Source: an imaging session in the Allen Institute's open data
# A motor cortex neuron that was quietest when it was needed

One neuron in a mouse's motor cortex was given control of a water spout. The brighter its calcium signal, the faster the spout slid towards the mouth. The spout arrived on all 140 trials, and kept arriving after the task had been made five times harder. By the score, this neuron had mastered its job.

Yet within each trial the neuron was at its dimmest while it drove the spout. It brightened about a third of a second after the tongue first touched the spout, when the work was almost done. Its background glow and the noise in measuring it were enough to bring the water, so it never had to do anything else. The session therefore shows a small patch of motor cortex under almost no pressure to learn. A handful of its cells mark the change from waiting to drinking, each in its own way, and in some that marking shifts over 26 minutes.

## The circuit and the task

Layer 2/3 of motor cortex combines sensory and other long-range input with local recurrent activity, and its cells change their firing as movements are learned. A brain–computer interface tests that flexibility by letting the experimenter choose which cell matters. In the published version of this task, mice raised the activity of this "conditioned cell" within tens of trials. Its response grew about 2.2-fold by trial 40, most neighbours changed little, and brief bursts produced most of the spout's travel in the last second before reward (Daie and colleagues, 2026, preprint).

Here 26 hand-picked cells were imaged 58 times a second, 120 µm deep in primary motor cortex, probably near the top of layer 2/3. The mouse was a female of nearly six months carrying a Cre-dependent Cas9 gene. The records name no gene edit, calcium indicator, cell type or training history. Three minutes of rest were recorded before the task.

On each trial the spout withdrew by 7 mm and a cue was given. The conditioned cell then had 10 s to bring the spout back, which advanced whenever the cell's brightness exceeded a threshold. Once it arrived, a lick within 2 s released water. The next trial began after a 3 s pause, and only once the signal sent to the spout had been low for 0.2 s. The gain between cell and spout was lowered four times, ending at a fifth of its starting value.

The signals are faint. Photon noise is about 15% of a cell's brightness in each frame, while the average responses are a few percent. Percentages below are changes in fluorescence, an indirect measure of firing. Values after ± and shading around curves are standard errors.

## The conditioned cell was dim during the approach

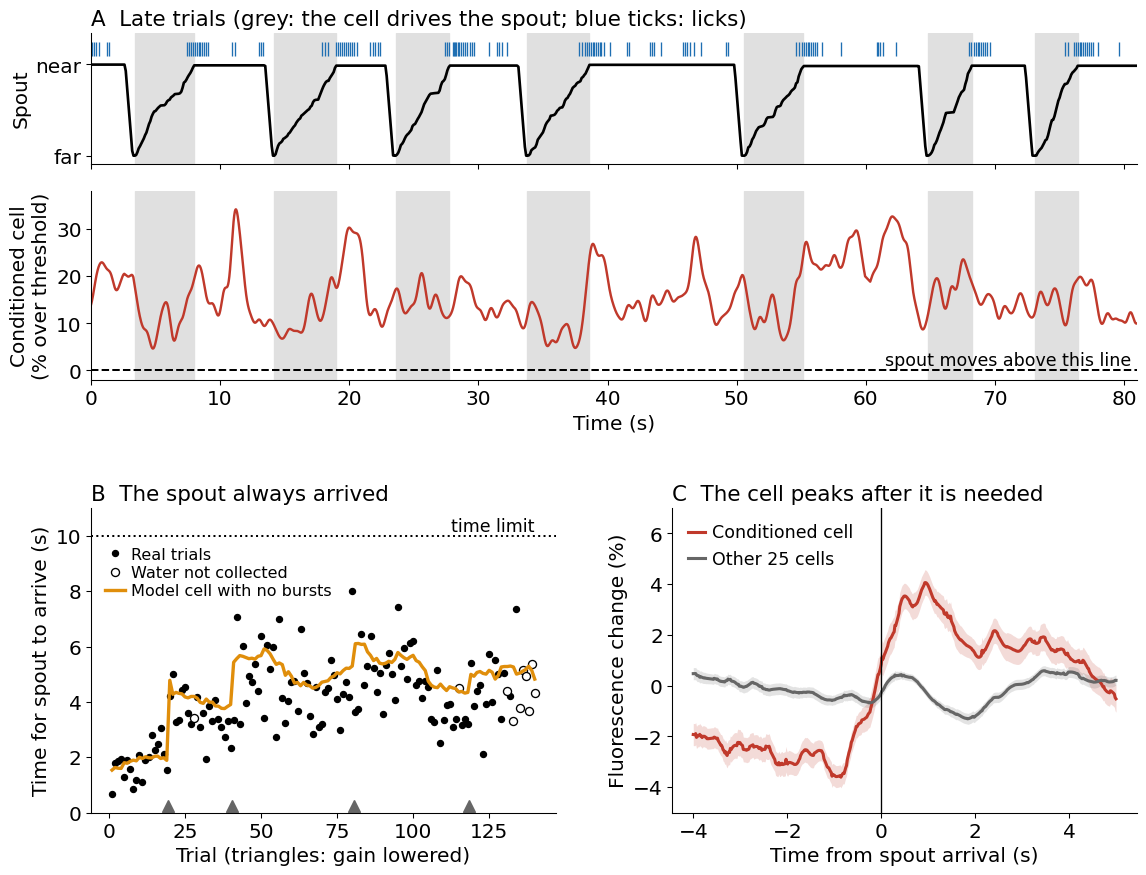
While the spout approached, the conditioned cell was 4.4% dimmer than during the remainder of the task. No other cell dropped as far, and the typical neighbour dropped 0.3%. In the two seconds after water, the cell was 5.8% brighter than during the preceding approach, and the difference had this sign on 119 of 129 rewarded trials. Approaches took up 36% of the session but held only 8 of the cell's 86 large rises, those exceeding 10% for half a second.

The timing was worse than chance. Real approaches took a median of 4.1 s. The same cell's activity, taken from random nearby moments, would have delivered the spout in 3.5 s.

Part of this follows from the rules, which favour starting a trial when the cell is low. But random moments put through the same starting rule still gave 3.7 s (95% range 3.5 to 3.9 s). They left the cell 1.2% below its running average, against 2.8% in real approaches. The rule thus accounts for about two fifths of the dimming. The remainder probably reflects what the mouse was doing: it was waiting rather than licking. Between trials, too, the cell sank to nearly the same level whenever licking stopped for more than three seconds.

## Background glow and noise were enough to move the spout

The threshold sat just below the cell's median brightness at rest. During the task the cell was 10% brighter than at rest, as was the whole field (11% for the typical neighbour). Even its quiet level, the dimmest tenth of any two minutes, lay 1 to 12% above threshold. Noise helped as well, because upward flickers advanced the spout while downward ones could not pull it back. The spout therefore crept forward almost continuously. After the first gain change, the final second of an approach supplied 24% of the travel, almost exactly the share expected at constant speed.

A model cell with no bursts, only this quiet level and photon noise, succeeds on every trial, in a median of 4.9 s. Both ingredients matter. The quiet level without noise succeeds on 69% of trials, and noise alone, in a cell sitting exactly at threshold, on 84%. The real cell's signal from the rest period would have succeeded on 86%.

The mouse supplied a further test by losing interest, probably because it had drunk enough. It left the water uncollected on ten trials, eight of them among the last ten. On those trials the spout still arrived in 4.4 s, against 4.5 s when it drank at the final gain.

One result does look like learning. At a fixed gain, after the first change, approaches shortened by about 0.03 s per trial. The burst-free model speeds up just as much, however, because the cell's quiet level crept upward. From early to late approaches the cell brightened by 10%, more than the typical neighbour's 6% but less than several other cells. A slow rise in steady firing cannot be excluded, though drifting focus would do the same.

The likely reason that no cue-driven burst developed is that nothing required one. No trial timed out, so there were no failures to compare with successes. Feedback was also degraded, because the signal sent to the spout kept freezing briefly, for about a quarter of the session in all. About two thirds of trials met the starting rule during such a freeze. These are plausible causes, and one session cannot test them.

## The conditioned cell followed the tongue

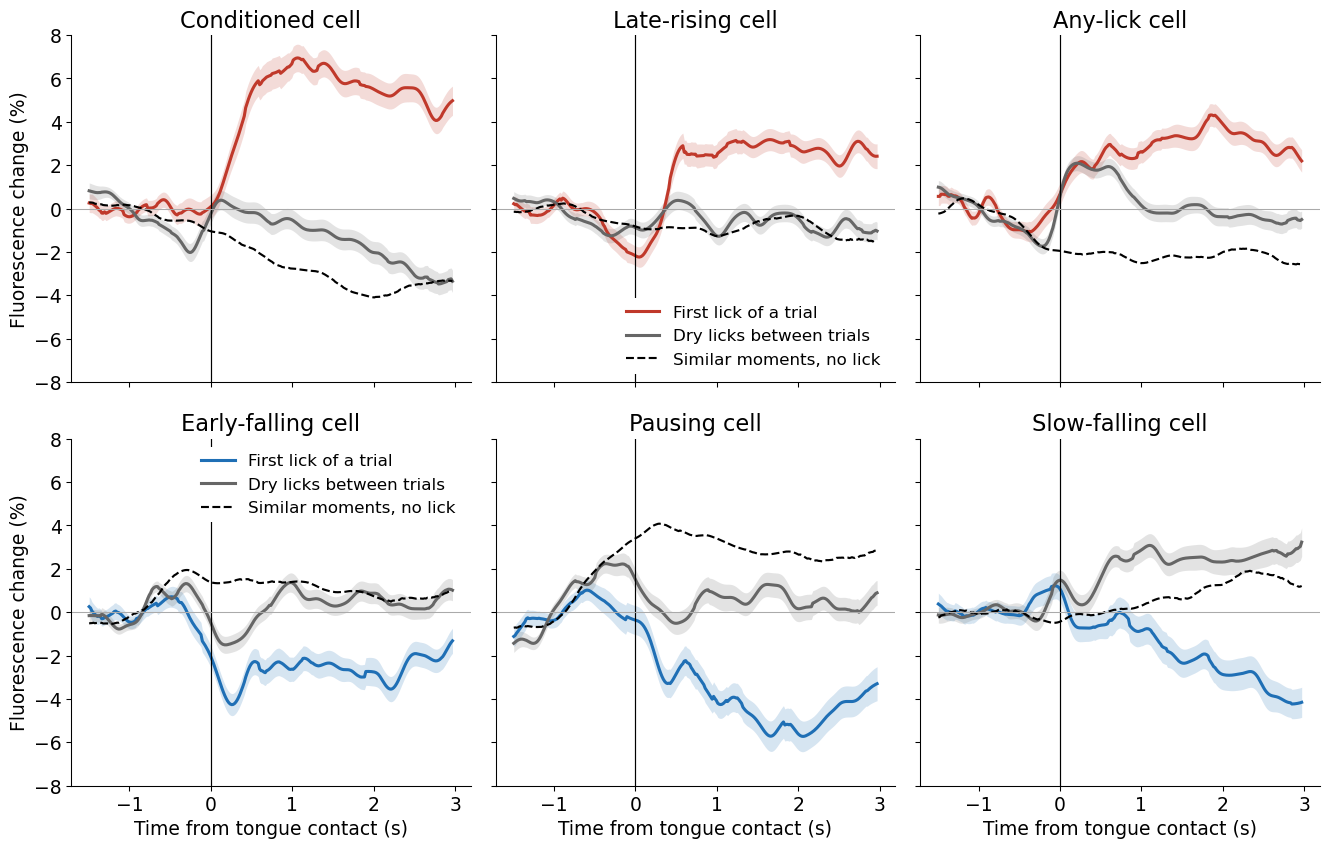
The cell's rise was tied to the first lick of the trial. It stayed flat until the tongue touched the spout, reached half its rise 0.34 s later (95% range 0.25 to 0.43 s), and remained raised for at least three seconds. This and the following responses are corrected for brain movement.

Water was not the trigger. The mouse usually began licking just before the spout had fully arrived. On 54 trials the first lick led the water by more than 0.7 s, and the cell had already risen by 3.9 ± 1.0% before any was delivered. Nor was the spout's arrival enough. On the ten uncollected trials the change after arrival was 0.0 ± 1.0%, against 6.3% on late trials with drinking.

Licks that earned nothing also lifted the cell. In the second after a trial's first lick it gained 4.1%. About 200 bouts of dry licking between trials added only 0.9 ± 0.4%, but they came while the cell was fading from the previous drink. At similar moments without a lick it lost 1.4% (dashed line), so the net effect of a dry bout was 2.3 ± 0.8%. Dry bouts were also shorter, typically two licks in the first second against six. Their smaller effect therefore need not mean that the cell cares about expected reward.

The simplest description is a cell that is low while the mouse waits and higher once it starts licking. It lags the tongue, so it is unlikely to launch the first lick, although a slow indicator would exaggerate the lag. It might receive touch signals from the mouth, or be released from inhibition that accompanies waiting. Work on the mouth regions of cortex, which this field may lie outside, makes both plausible. Cells in tongue and jaw motor cortex encode licking (Mayrhofer and colleagues, 2019), and orofacial cortex is briefly suppressed when mice must delay a lick (Esmaeili and colleagues, 2021). Choosing between them here would be a guess.

## Six cells divided up the start of drinking

Sixteen of the 26 cells differed reliably between approach and drinking, 11 upward and 5 downward. The pattern across cells repeated between odd and even trials (correlation 0.94). Ten of these changes were around 1 to 2%, small enough to come from the surrounding axons and dendrites or from leftover brain movement. The six shown above were the clearest. The conditioned cell rose by 5.7% and two neighbours by 2.7% each. Three others fell by 4.1%, 2.9% and 2.3%.

They did not switch together. The early-falling cell was halfway down 0.1 s before tongue contact, so it changed while the lick was being made. The any-lick cell was halfway up at about 0.1 s after contact. The conditioned cell followed at 0.34 s. The late-rising cell first dipped by 2% around contact, and was halfway up at 0.45 s. The pausing cell and the slow-falling cell reached their lowest points two to three seconds after contact. Only the coarse order is secure: the early-falling cell's drop led the rises of the conditioned and late-rising cells by about half a second in both odd and even trials. The other three had uncertain onsets.

The cells also differed in which licks mattered. The any-lick cell rose almost equally for dry licks and for a trial's first lick (2.4% and 2.7%), as a cell tied to mouth movement should. The pausing cell fell for both. The slow-falling cell was the oddest: it fell during drinking but rose by 1.7 ± 0.4% after dry licks. It stayed up for seconds, but much of that lasting rise came without any lick, as it recovered from drinking and the spout withdrew. It was also the cell most sensitive to depth movement, so a change of posture could explain the rest as well as any signal about an empty spout.

These cells do not behave as two fixed, opposed teams. During the three minutes of rest, the conditioned cell fluctuated with the two other rising cells (correlations of about 0.3). But it fluctuated about as closely with the slow-falling cell (0.35), its opposite during drinking. In the task, once average responses were set aside, no pair among the six correlated beyond 0.18 in either direction. Licks, water and cues predicted only 16% of the conditioned cell's half-second fluctuations in held-out data, and 11% or less in the others, though noise limits these figures. A plausible arrangement is that neighbours draw on different mixtures of movement and sensory input. Signals this faint say little about the connections between them.

## The most striking ensemble was moving tissue

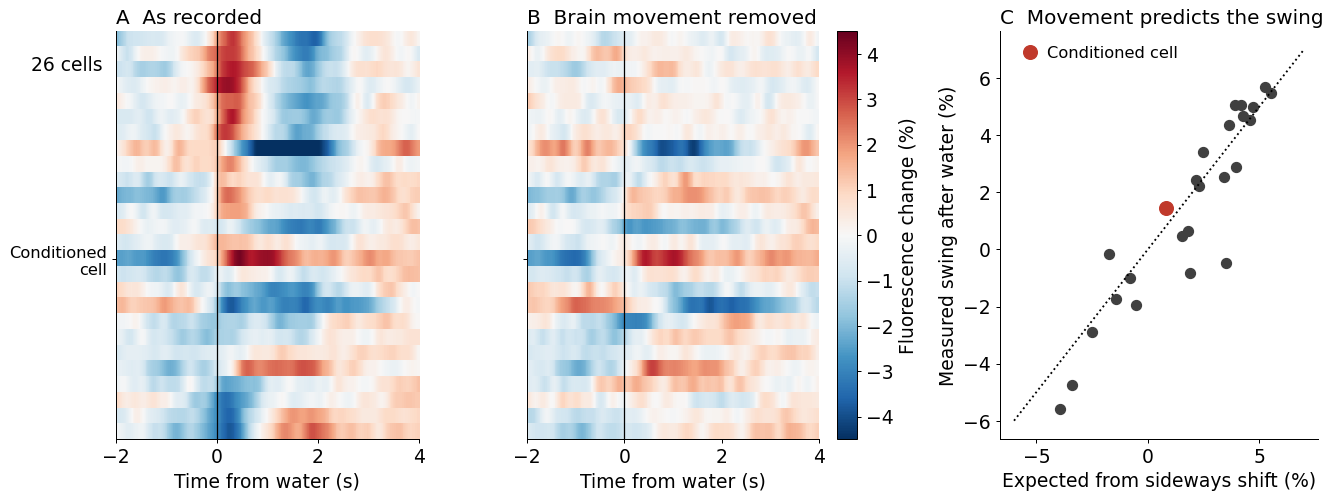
As recorded, the field seems to contain a tightly coordinated reward ensemble. Nine cells brightened just after water and dimmed about 1.5 s later, swinging by more than 3%. Two did the reverse. It resembles excitation followed by feedback inhibition.

It is almost entirely mechanical. Drinking displaced the brain sideways by roughly 1 µm on average. The microscope moved its measuring outlines to follow the cells, but only once a second. The outlines first lagged the displaced tissue and then were left behind when it returned, which would give a swing in each direction. Every jump of the outlines also revealed how sensitive each cell was to position: a step of about 2 µm changed a typical cell by 3.7%. Sensitivities measured away from drinking matched the size and sign of the swing across cells with a correlation of 0.92.

Patterns linked to sideways and depth movement together held 62% of the population's fluctuation above photon noise, against 19% for shuffled patterns. The sideways patterns alone held 33%. The full set held 70% during rest. Of 325 cell pairs, 90 correlated more strongly than 0.3 in either direction. Fewer than ten did once movement was removed. Depth movement is known to create false links between fluorescence and behaviour (Ryan and colleagues, 2020). The depth share is the less certain part here, because real activity that tracks posture would be removed with it.

The conditioned cell was among the least affected. Movement explained at most 6% of its signal, against 58% for the median cell, so the mouse was not simply steering the spout by shifting its brain. One shared event escaped this account. Just after the cue, 23 of the 26 cells dimmed together, by 0.9% on average over the field. The drop took only about a tenth of a second, which suggests an optical or mechanical cause more than a fall in firing.

## Drinking became crisper, and one cell's pause deepened

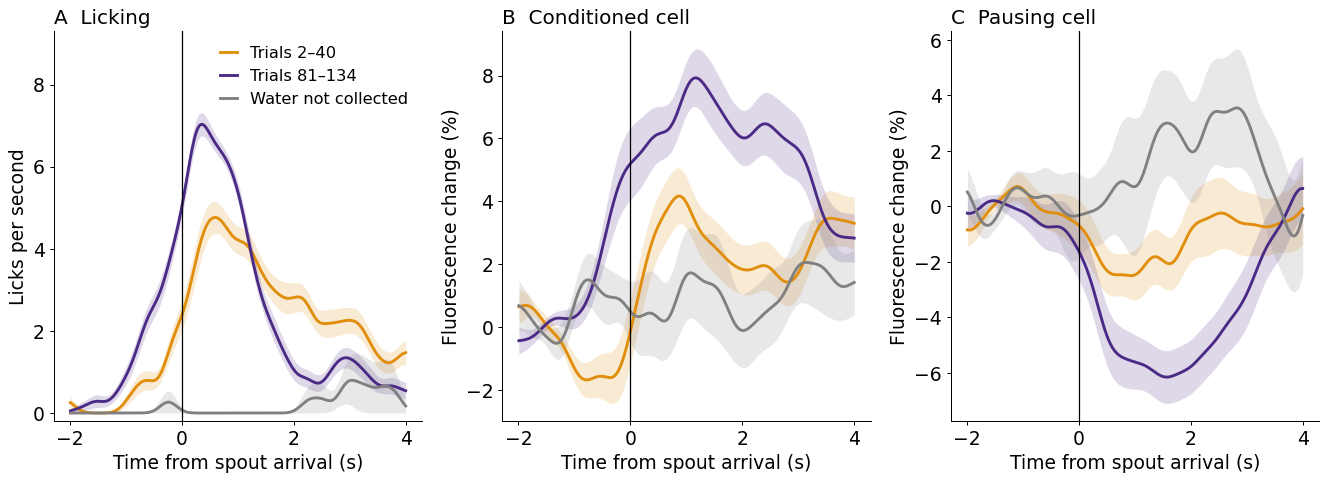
The mouse's behaviour did change. Between the first 40 trials and those after trial 80, licking in the first second of drinking rose from 5.3 to 6.6 licks per second. Lingering licks, two to four seconds after water, fell from 3.3 to 1.6 per trial. A loose bout had become a compact one. The first tongue contact also moved, from 0.13 s to 0.56 s before the spout's arrival. That shift came as the spout slowed and spent longer within reach, and it levelled off after about trial 40, so it is weak evidence of growing anticipation.

The pausing cell changed markedly. Its drop from approach to drinking deepened from 1.3% to 5.1%, and the trend held after allowing for the number of licks. The drop was absent before the first gain change, and more than half of it was in place by trial 40. The conditioned cell's rise was also larger late than early (7.1% against 4.7%), but it did not grow steadily. It was already 6.6% before the first gain change, sank to 3.1% in trials 20 to 40, and then recovered. The pausing cell's change could reflect stronger input as the movement became more stereotyped. Falling thirst or drifting focus could also contribute, since three weakly responding cells showed trends about as consistent.

Because the tongue met the spout earlier, the conditioned cell's rise slid forward into the end of the approach. In late trials it was 2.2% brighter in the last second than at the start of the approach, a difference absent early on. Seen only against the spout, this resembles the late-trial increase reported for successful learning. Seen against the tongue, the cell still did not lead: in the half second before the first lick it had changed by just 0.4 ± 0.8%.

This suggests a route to control, offered as a guess. A cell that accompanies an anticipatory movement will begin to help the spout along as that movement comes earlier, and a stricter threshold might then reinforce the movement. In this one mouse, on this day, the process went no further. The conditioned cell remained a marker of licking, and the spout came regardless.

